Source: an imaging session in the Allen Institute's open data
# A wait, a wind-up and a burst: how motor cortex delivers one neuron's activity to a machine

A thirsty mouse had to bring a water spout to its mouth using a single neuron in its motor cortex. The neuron usually did nothing at the starting tone. It stayed quiet for about four seconds and then burst, and the burst belonged to an ordered event that involved most of the cells imaged around it. Four cells wound up for a fraction of a second beforehand and turned down just as it began. A group of cells fired with it. Two more took over as the spout arrived.

The core of this event existed before the task started, and the neuron burst about as often and as strongly during the task as it had at rest. What distinguished the bursts that ended a wait was the lead-in. As the session went on, the burst kept its strength but came later and later, until the mouse began to run out of time.

## The circuit and the task

Layer 2/3 of motor cortex is a recurrent network that combines sensory and thalamic input and passes its output to the deeper layers that command movement. A brain-computer interface makes one of its cells, the conditioned neuron, directly responsible for reward. In published work on this task, mice raised that neuron's activity within minutes and fairly selectively, and connections changed most among cells that were active before the trial began (Daie and colleagues, 2026, a preprint).

Here, 24 hand-picked cells were imaged 150 µm deep in primary motor cortex of a 14-week-old male mouse, 58 times a second, for 103 seconds at rest and then 19 minutes of task. Their cell types and the mouse's training history are unknown. Activity is given as the percentage rise in calcium fluorescence above each cell's resting level, its brightness when quiet.

Each trial began with a tone. The conditioned neuron's fluorescence then set the speed of the spout, which had ten seconds to travel 7 mm. A lick on arrival released water. About three seconds later, once the neuron had been briefly quiet, the spout withdrew for the next trial. After about a dozen trials the experimenter cut the speed earned by a given signal by 29%.

The spout arrived on 94 of 105 trials, including the first 43, and the mouse collected 93 rewards. That immediate success needed no skill. Replayed through the same rule at the brightness it had in the task, the neuron's activity at rest would have delivered the spout in almost every ten-second stretch at the first setting. After the cut it would have done so in about three quarters, against the 88% that the mouse achieved.

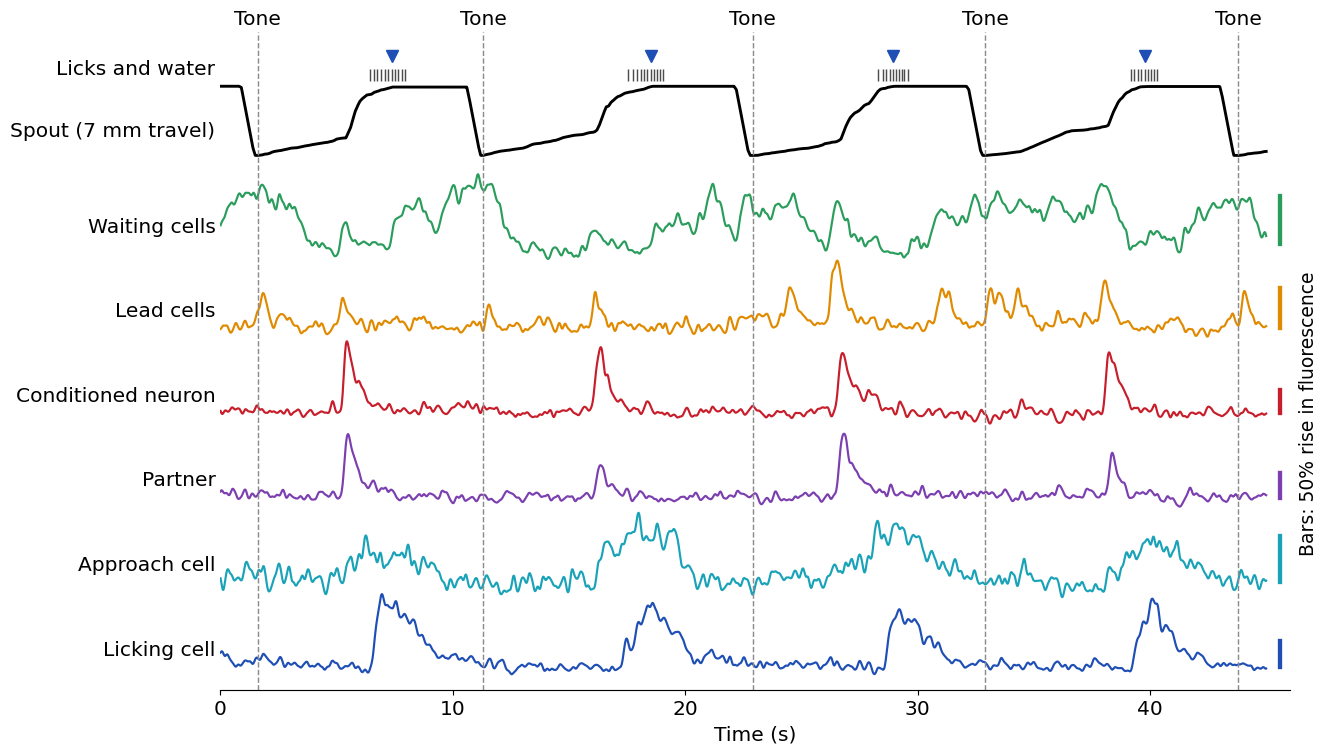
Four consecutive trials show the cells that matter most, named here for what they did. The two waiting cells are averaged together, as are the two lead cells.

## One burst, at a time the tone does not fix

Every successful trial contained a burst in the conditioned neuron, usually just one. On 22 trials a burst came early, and all 22 succeeded. These bursts looked like reactions: nine came as the spout withdrew, mostly 0.2 to 0.4 seconds after it started back, and the rest within a second of the tone. On 79 trials the neuron waited, for a median of 3.9 seconds and for anything from 1.4 to 10. These 79 delayed bursts are the reference for what follows. They reached a median of 123% above rest, and the average burst stayed above half its height for 0.6 seconds.

The readiness to burst built up during the wait. Among trials still waiting, bursts began at a rate of 0.09 per second between one and two seconds after the tone, 0.18 in the next second, and 0.4 to 0.5 thereafter.

The spout moved even while the neuron was quiet. The threshold for movement sat at the cell's resting brightness, so measurement noise pushed the spout forward at about 0.5 mm per second. This creep typically supplied the first 2.0 mm, and the second and a half after burst onset supplied 3.8 mm. Before the speed cut, creep ran at 0.8 mm per second and could have finished a trial by itself in about nine seconds. Afterwards it was not enough: on the four trials without a burst, the spout ended at 3.5 to 4.4 mm.

The creep raises a simple explanation, that the approaching spout triggers the burst when it reaches a certain place. In the published task, a pole on the spout lets the whiskers sense its approach. Here the middle 80% of bursts began between 1.1 and 3.1 mm, and when the spout was slowed, the wait lengthened while the typical position barely changed. On the other hand, faster creep did not shorten the wait from one trial to the next (rank correlation 0.08 once the trend over the session was allowed for, where a trigger tied to position would give roughly −0.3). Elapsed time thus seems to matter more than position, although the two advance together and are hard to separate.

## Four cells wind up before the neuron fires

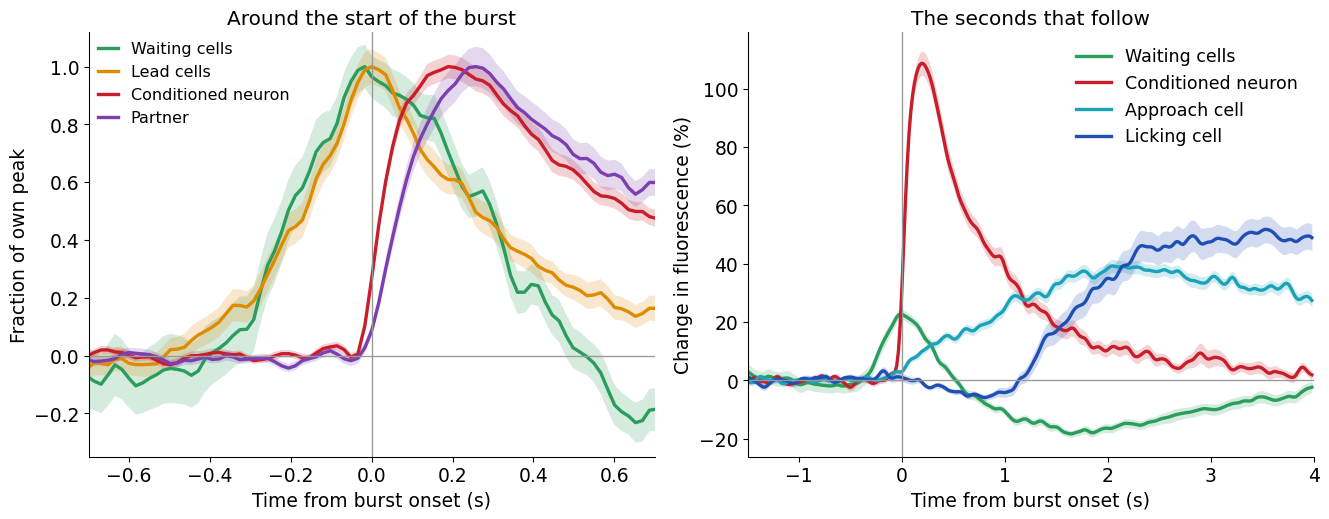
The burst was a group event. Of the other 23 cells, 21 changed their activity around it more than they did around randomly shifted times, and 13 changed by more than 10%. The smallest of these changes could be glow from surrounding axons and dendrites. The largest had distinct time courses and opposite signs, which a common background signal cannot explain. The curves above are averages over the 79 bursts, with standard errors shaded.

The two lead cells and the two waiting cells moved first. They reached half their rise 170 to 270 ms before the conditioned neuron did, and their combined activity rose ahead of the burst on 68 of 79 trials. The spout had not yet surged, so they were not responding to its rush forward. The wind-up lasted less than half a second, and these cells showed no slow ramp in the preceding two seconds.

On average, all four peaked within about 30 ms of burst onset and then declined. Because calcium signals outlast spikes, this implies that their firing dropped at about the moment the conditioned neuron's began. One other cell, the partner, followed the conditioned neuron by about 40 ms, and several weaker cells rose within about 100 ms either side of it. The order of the 16 most clearly activated cells repeated between odd and even trials (rank correlation 0.94). Sideways brain movement does not explain the sequence: the image was displaced by more than about 2 µm in only one of 75 measurements made within half a second of onset.

The size of the wind-up said little about the size of the burst (correlation 0.2 or less), whereas the conditioned neuron and its partner varied in size together (0.75). The early cells therefore seem to signal when the event will happen more than how strong it will be.

The hand-off resembles the switch from preparation to execution in motor cortex, which in a cued licking task is triggered by a signal passing from midbrain through thalamus (Inagaki and colleagues, 2022). A plausible guess is that the burst accompanies a self-started movement. The burst is not needed to cut the lead cells off, however: their transients fell to half height in about 0.2 seconds whether or not one followed. Nor does anything here show that the early cells drive the burst through synapses.

## Waiting cells give way to approach and licking cells

The waiting cells were the most tonic of the named cells. They began to climb about two seconds after each reward, before the spout withdrew, and stood more than 40% above their resting level at the next tone. In this they resemble the pre-trial cells that Daie and colleagues regard as preparatory. They lost much of that activity without any burst, sagging to about 20% during the wait. The wind-up lifted them back to 43% at burst onset, and a second and a half later they were down to 4%. They stayed low during licking. The two followed each other closely (correlation 0.79).

Two other cells filled the gap. The approach cell climbed steadily from burst onset, reached half its rise after 0.8 seconds and peaked near two seconds. It ran opposite to the waiting cells (correlations of −0.35 and −0.42). The licking cell stayed off until the spout was within reach, then switched on a median of 0.19 seconds after the first tongue contact, which came about 1.9 seconds after the burst.

The licking cell followed the act of licking whether or not water came. It peaked at a median of 113% on rewarded trials, and at 100 to 142% on the six trials when the mouse licked a dry spout. On the six trials with no tongue contact it reached only 12 to 48%. Since it usually followed the first contact, it more likely reports or sustains licking than starts it.

Licking displaced the brain by a few micrometres, and image movement tracked about half the variance of these two late cells, so their exact amplitudes deserve caution. Both, however, remained well above rest after the image had returned to its place, and the waiting cells were low with or without displacement.

These cells thus take turns, one set most active around the start of a trial and the other after the burst. Suppression of layer 2/3 cells at movement onset is known from whisker motor cortex (Sreenivasan and colleagues, 2016), and the waiting cells' final drop may be something similar.

## The ensemble was already there, but the lead-in was different

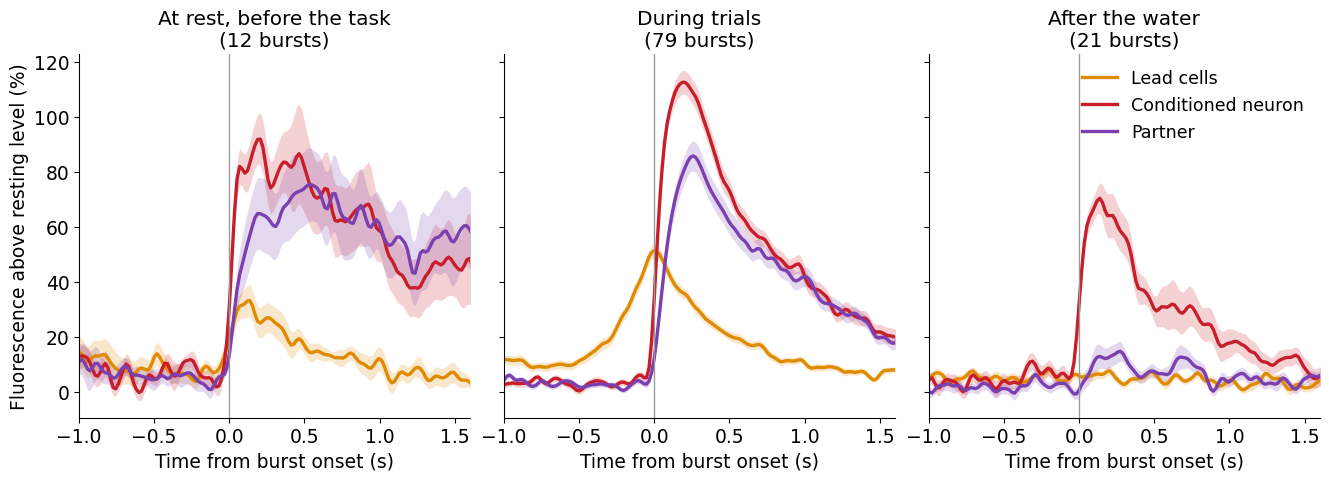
At rest, with no trials running, the conditioned neuron burst 7.0 times a minute with a median height of 124%. Over the whole task it burst 7.3 times a minute, and its delayed bursts had a median height of 123%. Resting bursts were more ragged, which makes their average in the figure lower and broader. The resting sample is only 12 bursts, and the neuron was presumably chosen for being active, but the task plainly required no new level of firing. The neuron's mean activity was in fact lower in the task than at rest (14% against 20%).

Its company was also largely the same. The partner's activity correlated with the conditioned neuron's at 0.85 at rest and 0.83 in the task, against a median of 0.09 for all pairs in the task. The two shared almost no frame-to-frame noise, so they were not the same patch of image measured twice. Across all 276 pairs, the pattern of correlations at rest predicted the pattern in the task at 0.78, where shuffling cell identities rarely gave more than 0.24. The cells recruited most strongly by resting bursts were also those recruited by trial bursts (rank correlation 0.70).

The lead cells were the exception. In the quarter second before a delayed burst they rose by 25%. Before a resting burst they did not rise at all (−1%), joining in only as it began. They also rose little (7%) before the nine full-sized bursts that came as the spout withdrew, so the lead-in was not a feature of every burst in the task. The waiting cells showed a hint of a lead even at rest.

It is tempting to conclude that learning attached the lead cells to the front of an existing ensemble, much as Daie and colleagues propose that preparatory activity is rerouted towards the conditioned neuron. This session does not show that happening. The lead was already 17% in the first eight delayed bursts and had no steady trend afterwards. It may have been learned on earlier days, or it may simply distinguish a prepared action from a fidget or a reaction.

## The tone reaches the lead cells and usually stops there

The lead cells also responded to the start of the trial. On the 83 trials without an early burst, they rose by 14% and 17% on average, reaching half their peak 100 to 150 ms after the tone. The spout finished withdrawing and began creeping at nearly the same moment, so the sound may not be the only cause. The conditioned neuron answered the tone with a burst on only about one trial in eight.

A clear transient in the lead cells was accompanied by a burst on 10 of 43 occasions at the start of a trial, but on 66 of 105 occasions later in the wait. Size explains only part of this difference. Among transients of moderate size, 35 to 70%, the figures were 18% at the start and 59% later. The few very large transients at the start were effective, however, with three of four accompanied by a burst.

Activity in the lead cells is therefore not sufficient to produce a burst. One guess is that the tone probes the circuit before it is ready. Another is that a response to the tone and a wind-up come from different inputs to the same cells.

The rising burst rate later in the wait came mainly from more frequent wind-ups. Lead-cell transients tripled, from 0.17 per second between one and three seconds after the tone to 0.55 per second thereafter, while the share accompanied by a burst barely changed (62% and 64%). Whatever builds up during the wait appears to act on the lead cells or upstream of them.

## After the water, the neuron fires without its usual company

On 21 of the 93 rewarded trials the conditioned neuron burst again, a median of 1.6 seconds after the water, when licking had stopped and its activity could no longer move the spout. These bursts, shown in the right-hand panel above, were smaller, with a median height of 70%, and they had a different make-up.

The lead cells gave no warning. The partner rose by only 8% over the first half second, compared with 64% in trial bursts. The waiting cells did not shut down, and carried on rising much as they did after other rewards. The smaller size of these bursts accounts for more than half of the partner's shortfall, since equally small trial bursts raised it by only about 30%. Both the remaining shortfall and the missing lead-in held when size was allowed for (p = 0.002 and p < 0.001). A few other cells still rose by 8 to 13%, so the conditioned neuron was not entirely alone.

The tightest pairing among these cells can thus loosen. That would fit shared input better than a strong direct link between the two, and it suggests that a burst in the conditioned neuron does not by itself silence the waiting cells. The neuron may take part in two different actions, one that fetches the spout and one that follows drinking. A second source of fluorescence overlapping the neuron cannot be ruled out.

## The burst stays strong while the wait grows

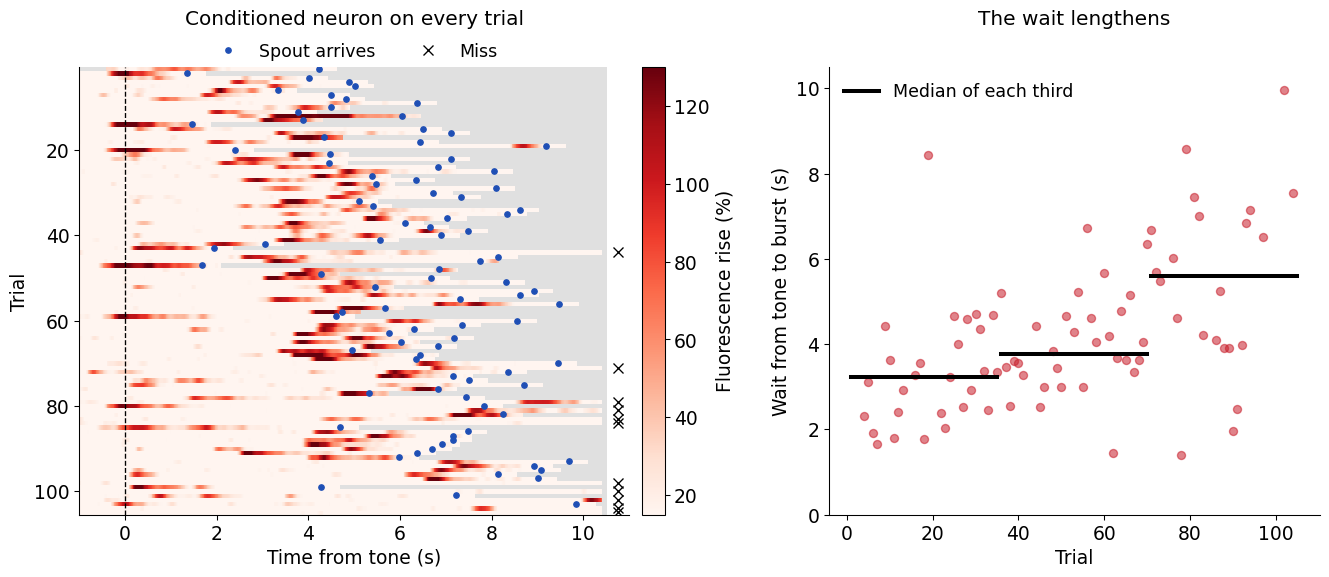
Performance declined over the session. In the left panel each row is a trial, with grey marking the time after it ended. The spout arrived on 35, 34 and 25 of the 35 trials in successive thirds. The median wait from tone to delayed burst grew from 3.2 to 3.8 to 5.6 seconds (rank correlation with trial number 0.51), and the trend held when only trials after the speed change were counted (0.43).

The burst itself did not weaken. Its median height was 111%, 130% and 130% in the three thirds, a modest gain that is the nearest thing to the published learning effect. Of the 11 misses, four had no burst, five had a burst later than 6.5 seconds, and two had a timely but weak one.

The apparatus contributed too. The neuron's resting brightness faded by about 6%, so the creep kept slowing even after the speed cut, from 0.56 to 0.45 mm per second. Six misses ended less than 1 mm short, about what that slowing cost over a trial. A slower spout might also explain the first increase in the wait, since bursts began near 2.0 mm in both of the first two thirds. It does not explain the second, when they began at 2.7 mm.

Other signs changed alongside the wait. The waiting cells reached the same level at the tone throughout, but held it less well: one to two seconds later they stood at 28% in the first third and 14% in the last. This did not predict the wait on individual trials, so it probably reflects the same slow change without causing it. Bursts after the water became more common, following 3 of 35, 9 of 33 and 9 of 25 rewards.

Fading thirst or engagement is the likeliest cause of the late slowing, though neither was measured. Whatever changed delayed the start of the event and left its strength intact.

## What this session can and cannot say

In this one mouse, control of a single neuron amounted to launching, about once per trial, a group event that the cortex already produced at rest. The named groups contain only one or two selected cells each, so their proportions say little about the cortex at large. Limb, whisker and pupil movements were not available, and the whole sequence may be the cortical signature of an ordinary body movement that happened to work. If so, any skill the animal had lay in when it made that movement.

